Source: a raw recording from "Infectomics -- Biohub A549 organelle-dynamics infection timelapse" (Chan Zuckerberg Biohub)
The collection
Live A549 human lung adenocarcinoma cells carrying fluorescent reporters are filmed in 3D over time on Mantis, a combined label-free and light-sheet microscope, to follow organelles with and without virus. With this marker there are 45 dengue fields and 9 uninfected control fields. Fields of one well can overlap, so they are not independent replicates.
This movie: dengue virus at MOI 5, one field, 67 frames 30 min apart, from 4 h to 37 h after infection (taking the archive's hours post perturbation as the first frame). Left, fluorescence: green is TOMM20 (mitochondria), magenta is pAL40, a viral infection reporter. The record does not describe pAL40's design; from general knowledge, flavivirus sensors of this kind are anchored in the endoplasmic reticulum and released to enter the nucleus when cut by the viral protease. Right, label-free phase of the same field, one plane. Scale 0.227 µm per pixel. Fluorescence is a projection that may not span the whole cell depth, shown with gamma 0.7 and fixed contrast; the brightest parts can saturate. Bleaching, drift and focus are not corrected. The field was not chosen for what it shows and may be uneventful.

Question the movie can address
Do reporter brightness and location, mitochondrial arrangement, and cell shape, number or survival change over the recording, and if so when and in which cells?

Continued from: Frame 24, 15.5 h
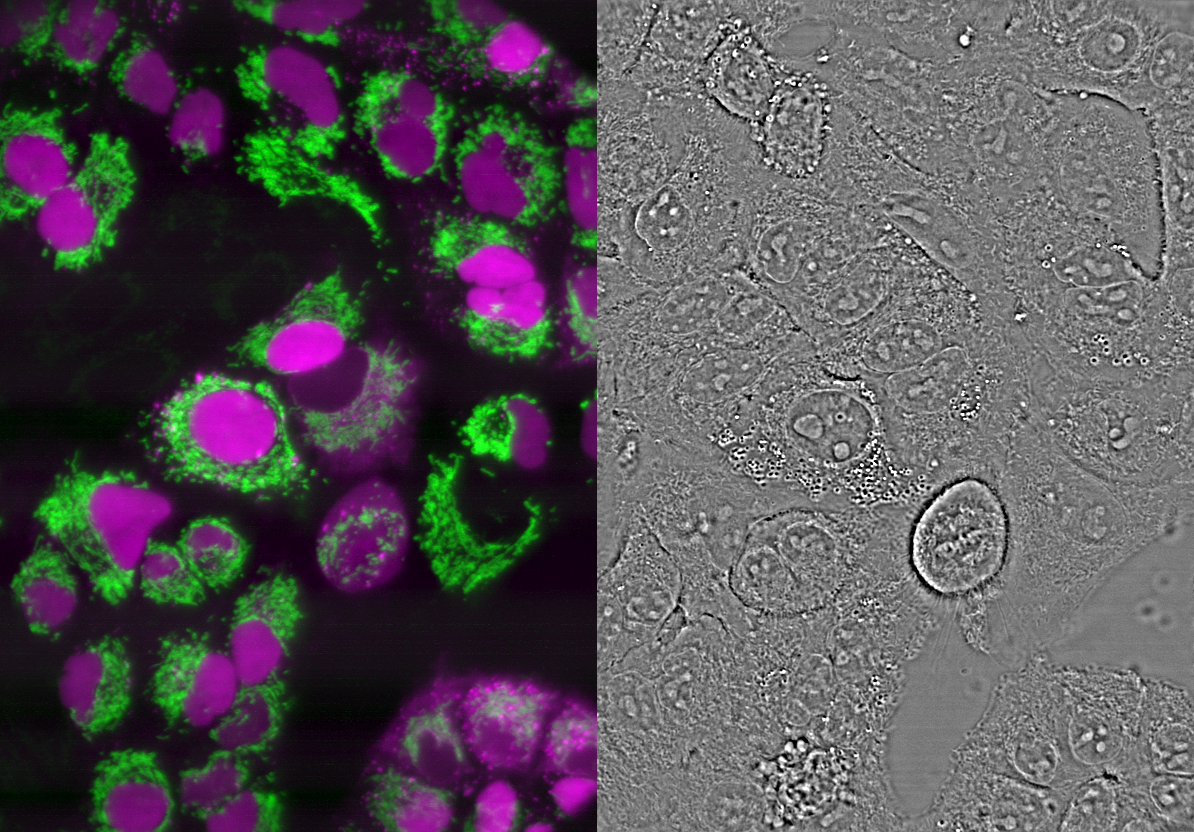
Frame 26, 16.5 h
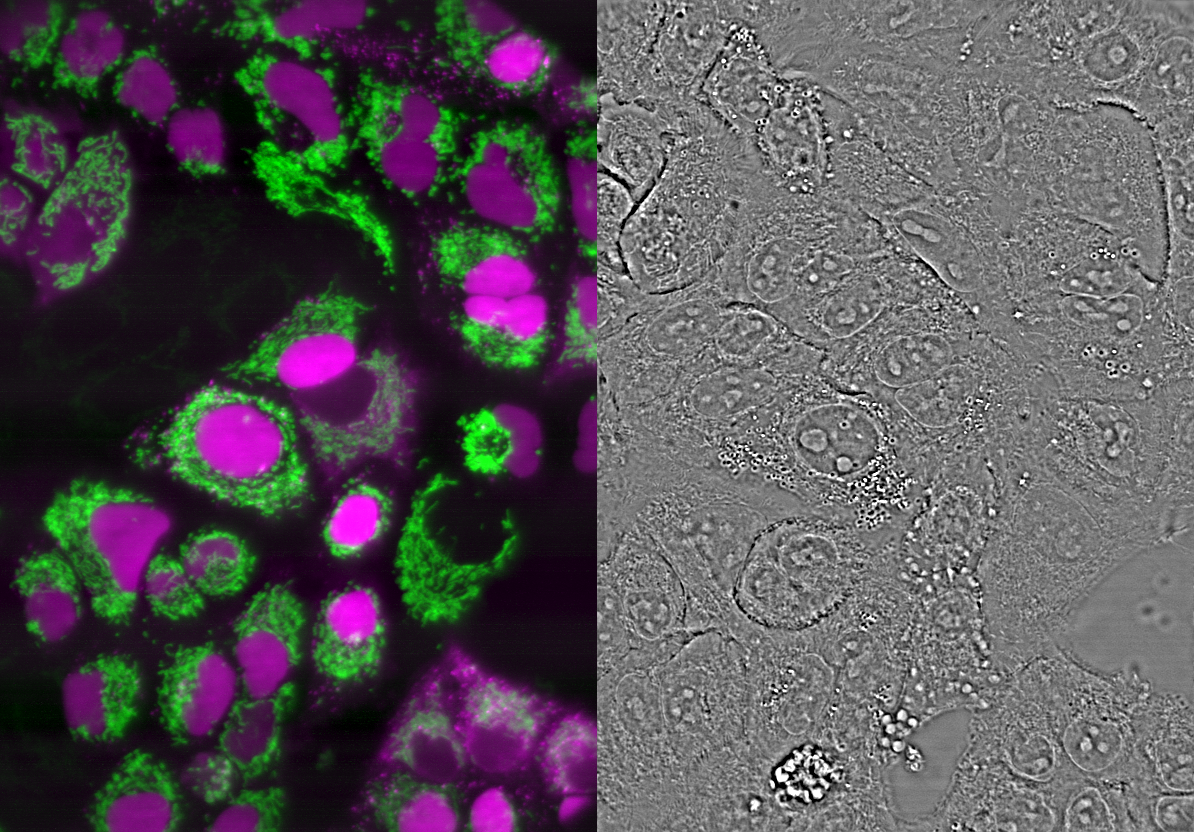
The first candidate completes division, so a cell with strong presumed protease readout can still get through cytokinesis. Two daughters are separate by 16.0 h, with pAL40 already gathering in their centres, and by 16.5 h it fills both nuclei intensely, ringed by mitochondria. Such rapid recovery fits re-import of soluble, already released reporter after the envelopes reform, with little new cleavage needed. Small newborn nuclei also concentrate it, so the brightness does not show higher protease activity.

The upper-left pair follows. The upper cell rounds and loses its nuclear pAL40 by 16.0 h and is probably two small daughters by 16.5 h, when its partner rounds and loses its signal too, probably entering mitosis. The 30 min offset supports two separate cells, perhaps sisters. The central pair's dim nucleus stays dim.

The blebbing cell collapses by 16.0 h: its nucleus and mitochondrial threads give way to a shrunken remnant of TOMM20 and faint pAL40 within bright vesicles. That sequence strengthens the case for apoptotic-type death, though an infection link remains unproven.

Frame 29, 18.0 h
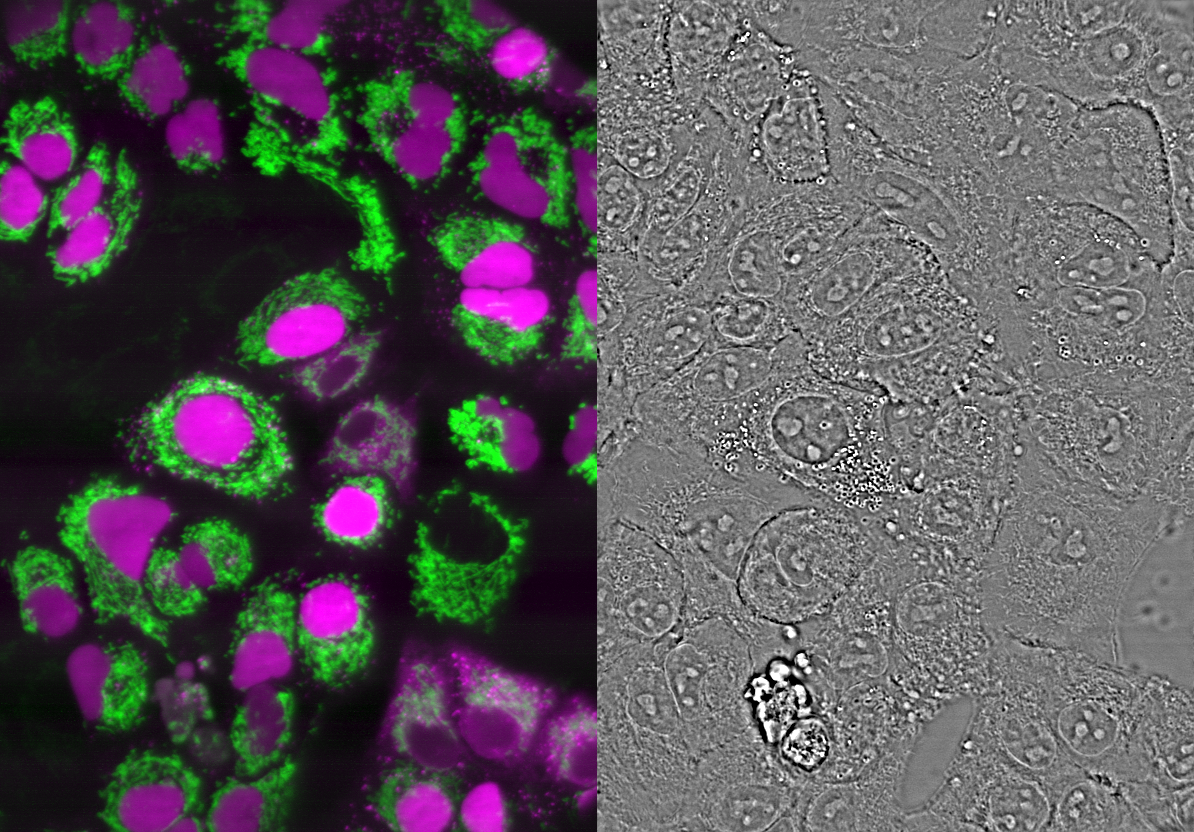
The dividing cells now provide a useful control for pAL40. The central pair's formerly dim cell rounds by 17.5 h, proving it separate from its bright partner, and is two daughters by 18.0 h. Their nuclei remain darker than the reporter-filled cytoplasm, whereas the upper-left partner's daughters, separated by 17.5 h, already have strongly filled nuclei. Nuclear reassembly alone therefore does not necessarily trap pAL40, which favours already cleaved, soluble reporter in the bright lineages and weakens my earlier appeals to ordinary reassembly. Different expression levels and only one early time point limit the comparison. Mitochondria persist in all these daughters.

A spread cell beside the existing remains, with intact mitochondria and moderate nuclear pAL40 at 17.0 h, collapses into blebs by 17.5 h and loses most of both signals, probably through apoptosis with membrane leakage. Like the first cell to die, it had a moderately filled nucleus, yet the brightest cells survive, so infection is not established as the cause.

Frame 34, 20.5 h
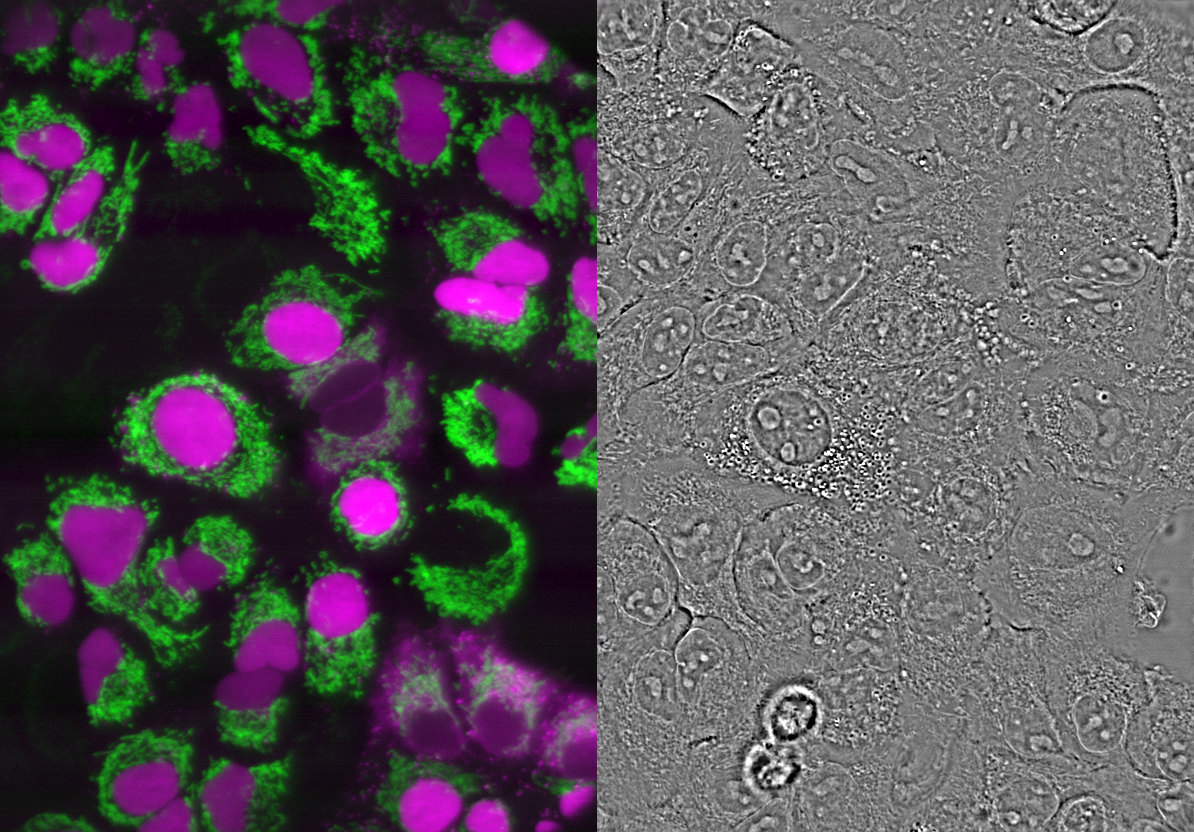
The two newborn cells at the centre strengthen the argument that nuclear pAL40 is more than a by-product of division. Their nuclei enlarge and come to lie almost against each other by 20.5 h, yet still hold less pAL40 than the surrounding cytoplasm, more than 2 h after their envelopes re-formed. The pAL40-rich cluster near the lower edge likewise keeps relatively dark nuclei. Both probably have little protease activity and mostly uncut reporter, although expression level could still contribute. A pAL40 line between the newborn nuclei fits reporter on their envelopes or intervening ER.

The strongly positive cells, including the large granular one, keep filled nuclei and mitochondrial networks, so apparent protease activity has been tolerated for many hours. In the two dead cells, the blebs tighten into rounded bodies, and the remaining TOMM20 and pAL40 fade almost completely by 20.0 h, consistent with leakage or degradation after membrane failure. Nearby living cells close the small gap in the monolayer, so spreading continues.

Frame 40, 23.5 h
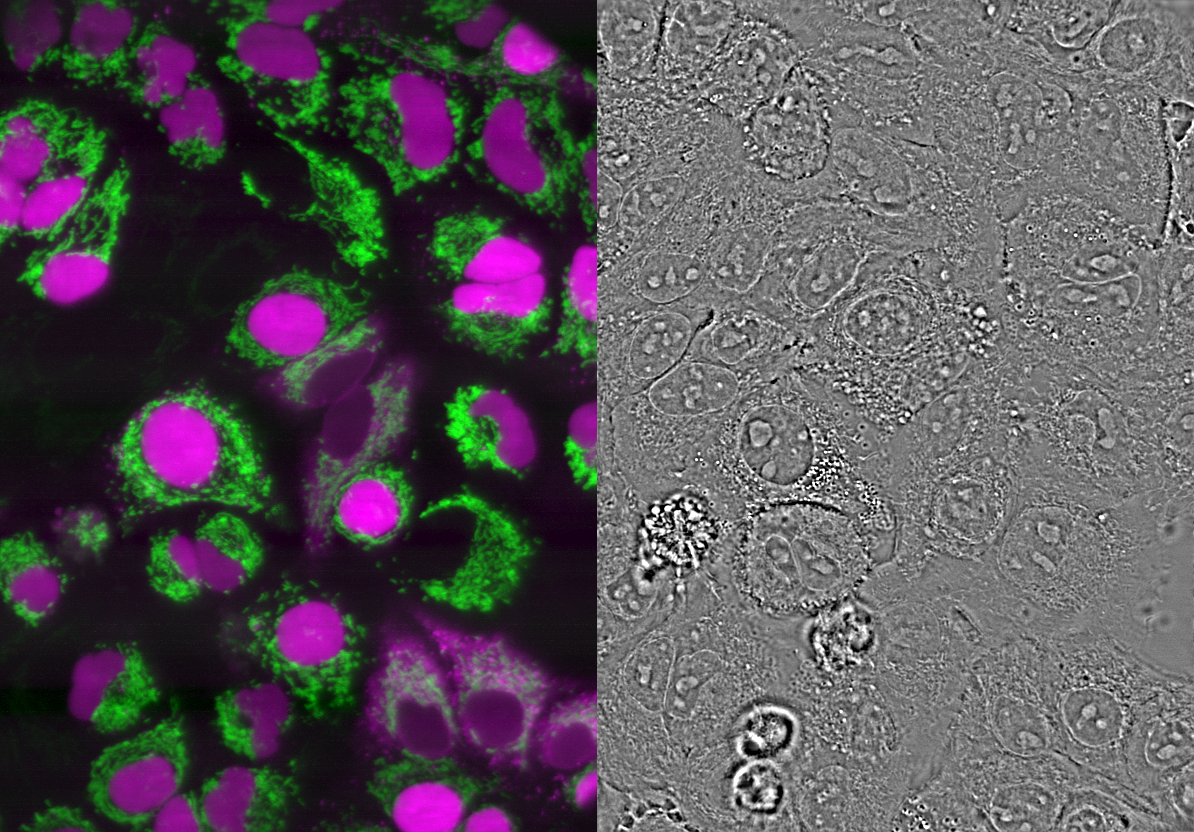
Cell death now reaches two more cells with moderate nuclear pAL40, while the most strongly reporter-positive cells survive. The upper member of an apposed pair collapses into blebs by 22.0 h, although its partner lives on. The large cell with the wedge-shaped nucleus follows by 22.5 h: pAL40 is briefly left in two compact bodies, probably nuclear fragments, then is largely lost by 23.0 h. Both kept extended mitochondrial networks until the last frame before collapse, so any commitment to die came without visible mitochondrial breakdown. Such abrupt blebbing and signal loss fit apoptosis followed by membrane failure. Infection may contribute, but reporter brightness does not predict these deaths, perhaps because it also depends on expression level.

Survivors rearrange around the losses; a bright cell beside the first remains spreads its mitochondria more evenly around its nucleus. The central newborn cells elongate and their nuclei begin to separate, still darker than their cytoplasm about 5.5 h after division, which continues to suggest mostly uncut reporter.

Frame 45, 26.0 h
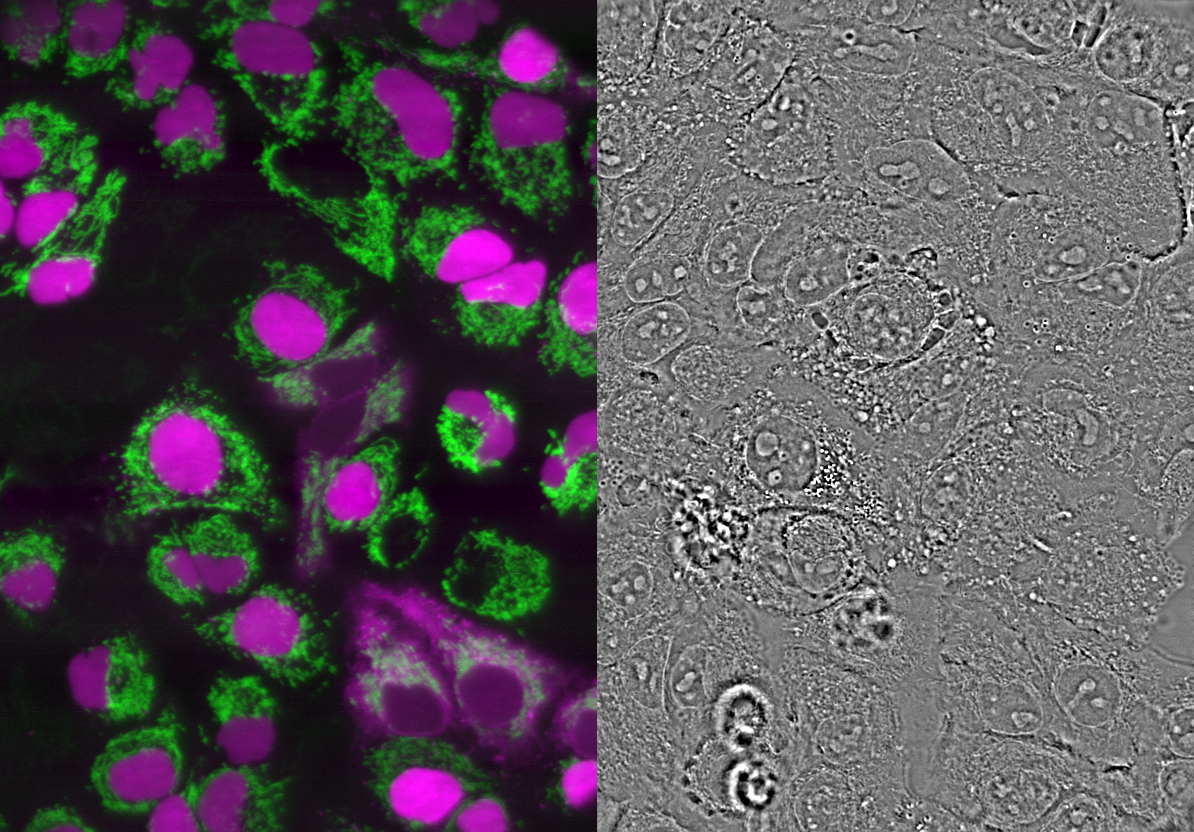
The cell cycle still runs late in infection: the TOMM20-bright, pAL40-poor cell above the reporter-rich cluster draws in its margins by 25.0 h and becomes two rounded daughters by 25.5 h. By 26.0 h each daughter has mitochondria around a dark nucleus, so both inherit organelles. The brief TOMM20 dimming, almost complete in the smaller daughter, was probably mitochondria lifted out of the sampled depth. Its infection state stays unknown because it barely expresses the reporter.

The central newborn cells still hold less pAL40 in the nucleus than in the cytoplasm 8 h after division, as do the reporter-rich cells below, which argues for mostly uncut reporter and little protease activity.

No new collapse is evident. The large positive cell above the newborns develops phase-dark clefts or vacuoles along its border at 25.5 to 26.0 h, which could be edge retraction or early injury. Its filled nucleus and mitochondrial network look unchanged, so it is not yet dying visibly. Residual signal in the latest remains is gone by 25.5 h.

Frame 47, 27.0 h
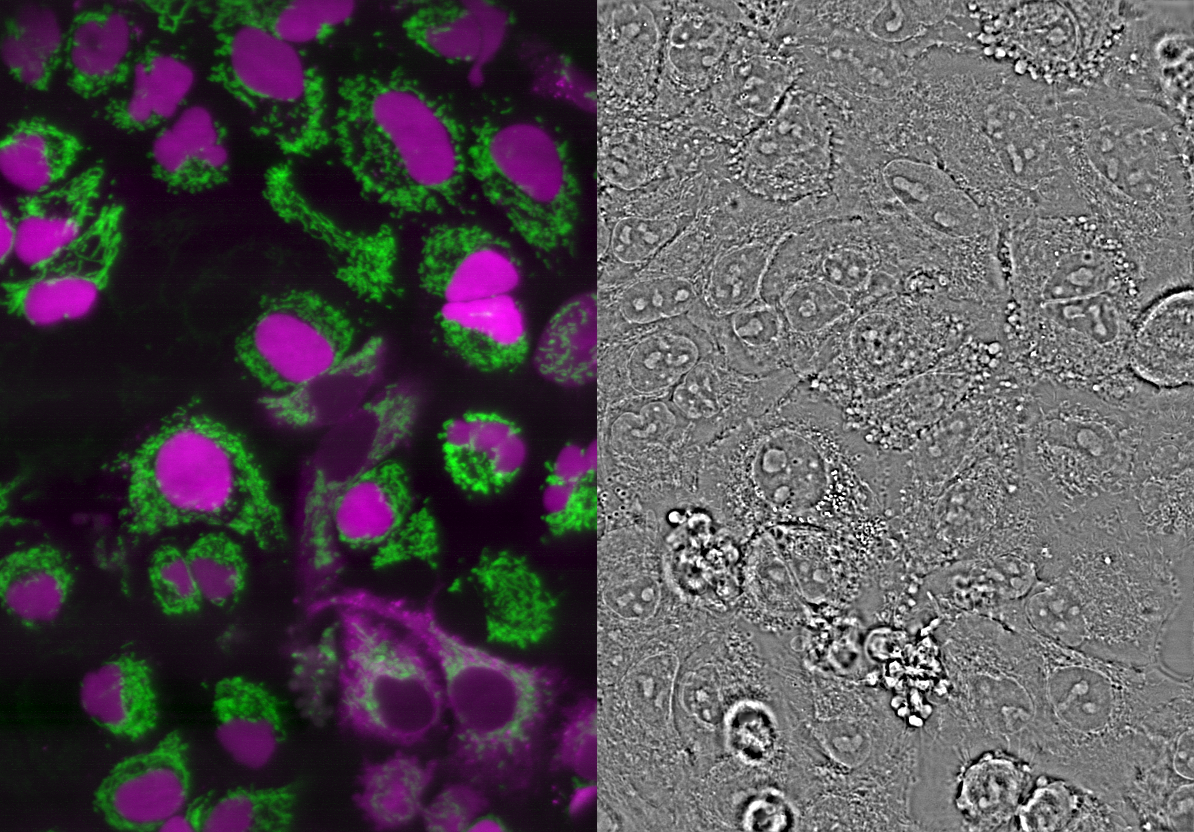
Strong nuclear pAL40 still does not commit a cell to one fate: one bright cell divides while others die. Beside the reporter-rich cluster at the lower edge, a strongly positive cell rounds by 26.5 h with retraction fibres and pAL40 spread throughout, then becomes two rounded daughters by 27.0 h. At the right edge, another strongly positive cell rounds by 27.0 h, its nuclear pAL40 dispersed and mitochondria scattered, probably in mitosis.

The lower daughter of the first candidate collapses by 26.5 h, about 10 h after its birth, with pAL40 briefly lingering in a compact body and extended mitochondria until 26.0 h. Its nucleus had been near display saturation when newborn and had faded to a moderate level as it enlarged, so an early, strongly activated lineage is now losing members. The bright cell near the upper-right corner becomes a dim, blebbed remnant between 26.5 and 27.0 h, probably also by apoptosis, although the field edge cuts it off.

The clefts around the large positive cell have gone by 26.5 h. Reversible edge retraction or an early injury could both explain them; its filled nucleus and mitochondria are still unchanged at 27.0 h.

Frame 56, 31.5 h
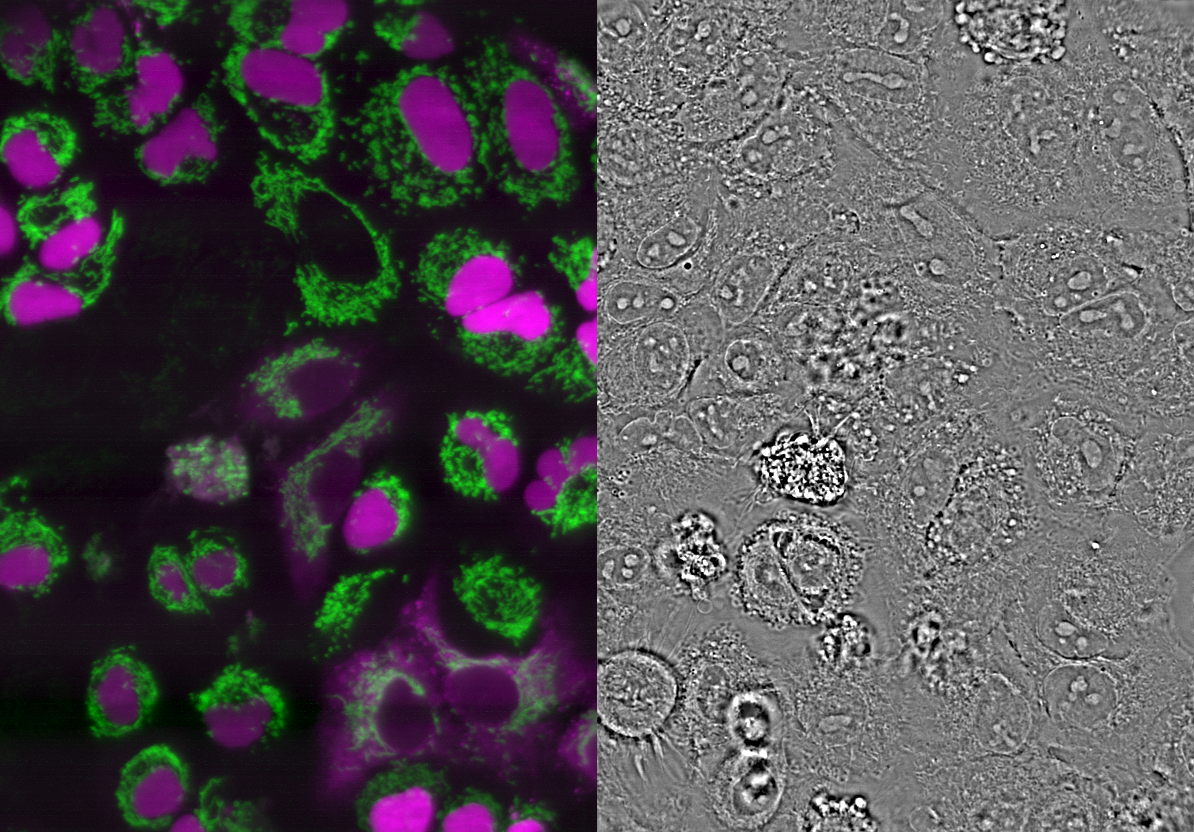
Death now clearly reaches strongly reporter-positive cells, so presumed protease activity can be tolerated for many hours but does not protect against later collapse. The positive cell above the central newborns loses its nuclear pAL40 and nearly all TOMM20 between 27.0 and 27.5 h, leaving a patch of vesicles in phase. The large granule-filled cell keeps a filled nucleus and extended mitochondria through 29.0 h, then by 29.5 h is a shrunken, blebbed body with punctate TOMM20 mixed with residual pAL40. A cell at the bottom edge blebs at 31.5 h and loses its signals. Apoptosis is likely, and accumulated viral stress could contribute, but the cause is not shown. In the apposed pair left of centre, coarse phase-dark vacuoles open between and over the cells from 27.5 h, yet both nuclei and their mitochondria persist.

Other strongly positive cells survive and divide. The lower-edge daughters concentrate pAL40 in their nuclei from 27.5 h, and the right-edge cell has become two by then, supporting re-import of soluble reporter after mitosis. The central newborns keep darker nuclei and networked mitochondria, still suggesting little cleavage. A reporter-poor cell at the left rounds on retraction fibres by 31.5 h, probably entering mitosis.

